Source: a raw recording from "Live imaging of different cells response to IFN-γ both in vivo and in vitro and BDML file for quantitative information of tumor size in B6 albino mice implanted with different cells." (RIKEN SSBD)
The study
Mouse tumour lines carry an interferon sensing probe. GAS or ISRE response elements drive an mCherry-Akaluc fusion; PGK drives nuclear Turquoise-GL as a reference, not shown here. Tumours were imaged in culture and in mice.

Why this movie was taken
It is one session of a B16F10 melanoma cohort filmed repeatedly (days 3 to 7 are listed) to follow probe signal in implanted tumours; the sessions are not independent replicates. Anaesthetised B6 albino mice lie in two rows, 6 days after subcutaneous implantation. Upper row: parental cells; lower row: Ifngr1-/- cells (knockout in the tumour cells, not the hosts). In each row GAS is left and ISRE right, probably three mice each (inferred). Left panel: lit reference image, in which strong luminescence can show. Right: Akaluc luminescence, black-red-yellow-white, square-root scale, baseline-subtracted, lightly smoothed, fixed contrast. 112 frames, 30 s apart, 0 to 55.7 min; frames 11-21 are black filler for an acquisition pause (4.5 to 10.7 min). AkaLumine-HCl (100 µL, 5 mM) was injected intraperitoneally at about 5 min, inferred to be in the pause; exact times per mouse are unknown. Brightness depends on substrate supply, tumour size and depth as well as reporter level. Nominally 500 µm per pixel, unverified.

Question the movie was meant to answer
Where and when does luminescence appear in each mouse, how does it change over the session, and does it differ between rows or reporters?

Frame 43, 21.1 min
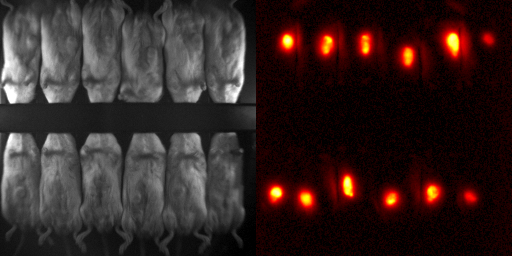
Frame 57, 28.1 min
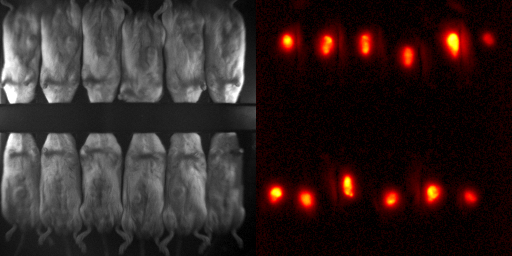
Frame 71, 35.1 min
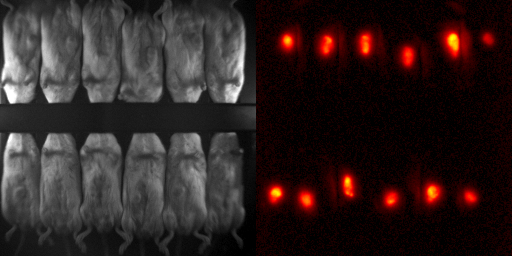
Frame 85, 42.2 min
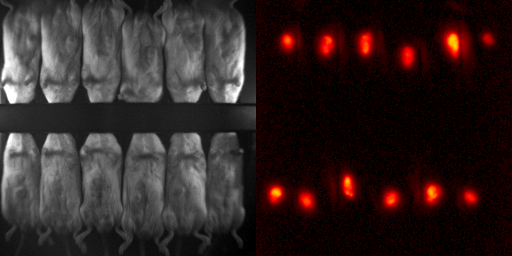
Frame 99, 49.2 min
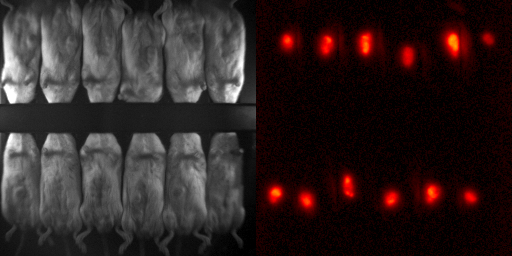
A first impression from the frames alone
One tumour's light waxes and wanes about every six minutes, and the swings do not shrink as its mean output falls. Seen: crests near 18, 24, 31, 38, 44 and 49 min and another upstroke at the end, with no matching movement of the lit body outline. Falls of about a quarter occur both near the start (18 to 21 min) and late (44 to 46 min), and the last rise is about 60%, although the mean has dropped. Inference: proportional swings look like a factor multiplying the light, such as oxygen, ATP, or blood volume and oxygenation absorbing red light, more than repeated pulses of new substrate. Established: Akaluc needs oxygen and ATP, haemoglobin absorption depends on oxygenation, and tumour flow can cycle, usually more slowly than this. Interferon-driven transcription cannot fall and recover on this scale.

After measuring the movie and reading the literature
A tumour's glow waxes and wanes every six minutes
In one anaesthetised mouse, the light from an implanted melanoma fell by about a third and recovered six times, every five to seven minutes, without the animal visibly moving; changing blood or oxygen supply is the likely cause but was not measured, and whether this is a true rhythm is only moderately supported.

One of twelve tumours on day 6, and one of sixty tumour recordings over five sessions, shows a large repeated swing in light. What counts against a strict rhythm comes first. A spectral test gives p=0.16. An autocorrelation test gives 0.007 to 0.057 depending on detrending and start frame, and does not survive correction for twelve tumours. The final upstroke coincides with brightening in at least four other mice, so it should not be counted. Oxygen, flow and breathing were not recorded, so the cause is untested.

The fluctuation itself is plain. From about 18 min the third parental GAS melanoma loses 30 to 36% of its light and recovers, six times, at 5 to 7 min intervals. As the mean drops from 49 to 29 units the relative swing stays near a tenth, while the absolute swing shrinks in step. The body outline is still, empty background does not follow, all parts of the tumour and a distant glint do, and neither saturation nor the colour scale made it.

Elsewhere the evidence is mixed. The same position repeats six minutes on day 5 at half the amplitude, not on days 3, 4 or 7; day 7 shows irregular bursts. Across the cohort 8 to 14 of 60 recordings pass, where about three are expected and the test's simulated error is 3 to 8%. Passing tumours include parental and knockout, GAS and ISRE. The test misses weak rhythms. These are repeated sessions of one cohort, not replicates.

A factor multiplying the light fits best. Falls are about ten times faster than net decay, too fast for substrate simply ceasing to arrive, although flow-driven delivery with washout remains possible. Transcription is too slow. In xenografts a tourniquet cuts luciferase light within two minutes and release restores it; air alone restores it after death (PMC3723249). I infer changing perfusion or oxygenation, about 60%. Whether it begins in the tumour's vessels or in the whole anaesthetised animal cannot be told.

The matching source paper, PMC10511040, imaged every 30 s but kept only each mouse's maximum; I saw no within-session swings reported in the passages read. Tumour oxygen cycling is usually given as 2 to 5 per hour; this swing is near ten. What is left as new is a spontaneous swing of this size and speed in an unperturbed tumour's bioluminescence: a new case of a known kind, seen clearly once. Practically, a one-third swing lies inside a measurement reduced to its peak. Oximetry with a constitutive Akaluc tumour would decide the cause.

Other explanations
1. Substrate pulses from the peritoneum: about 12%. Against: falls ten times faster than net decay and proportional amplitude. Flow-driven delivery with washout is not excluded and overlaps the best explanation.
2. Whole-animal anaesthetic, breathing or heating cycle: a version of the best explanation, roughly half its weight. For: uniform gain; several mice rising together at the end. Against one shared equipment cycle: pair correlation 0.04 without the last frames; it is 0.15 with them.
3. Pressure, posture or skin fold altering escape of light: about 10%. Against: still outline, halo and glint share the swing. For: small centroid shift with brightness. Sub-pixel changes not excluded.
4. Slow irregular noise read as rhythm: about 30% for the periodicity, not for the fluctuation. For: spectral p=0.16, autocorrelation p up to 0.057, no survival of correction. Against: equally regular on day 5; 8-14 of 60 pass, with pipeline false-positive rate 0.03-0.08 on simulated noise, at most about 5 expected.
5. Camera, lamp or display: under 3%.
6. IFN-gamma transcription: under 1%; too slow (established), and knockout tumours also pass the rhythm test.

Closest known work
Nearest, PMC3723249 (opened in part). Same: tumour bioluminescence changes within minutes and reversibly with blood flow and oxygen while substrate is present. Differs: imposed tourniquet, drug or hypoxia, firefly luciferase; no spontaneous rhythm in the text read. Left as new: a spontaneous, repeated swing of about a third in one unperturbed tumour.
PMC7793090 (opened in part). Same: spontaneous cycling of tumour flow and pO2. Differs: 2-5 cycles per hour, not by bioluminescence.
PMC4647875 (opened in part). Same: isoflurane mice, systemic and tumour-specific oxygenation fluctuations. Differs: MRI, dominant rate below 3.6 per hour.
PMC10511040 (opened in part). Same assay; peak value only.
PMC6297191 (not opened; abstract). Photoacoustic baseline variation over 75 min; no minute rhythm in the abstract shown.

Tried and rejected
Could processing make it? The luminescence was baseline-subtracted, lightly smoothed and mapped to a square-root colour scale. Inverting the map two ways gives the same falls, and there is no saturation. Temporal smoothing is unlikely: one tumour has frame-to-frame correlation 0.03. Detrending moves the p-value (0.007-0.057) but crests are visible in the undetrended sum. One frame per 30 s could alias a faster, very steady cycle; exposure time is unknown, so this is not excluded. Summing the tumour hides local differences, but its parts agree.
Test can fail and can find: on simulated noise it fires in 3-8%; an injected 5.9-min sine is found in 100% of runs at amplitude 0.12, 63% at 0.06 and 15% at 0.03. Weak rhythms would be missed, so absence elsewhere is not shown.
Rejected or unusable: spectral peak (p=0.16); common cycle in all mice; motion; lit tumour patch as blood readout; body skin away from tumour, r=0.19; glint as general second view, 0.53 on day 5 and following mouse 5 on day 7. Lower-row third mouse has a similar SD (0.100) but it is frame-to-frame noise. Median SD by day 0.032, 0.026, 0.044, 0.045, 0.072: noise and brightness not matched, so no claim about tumour age.

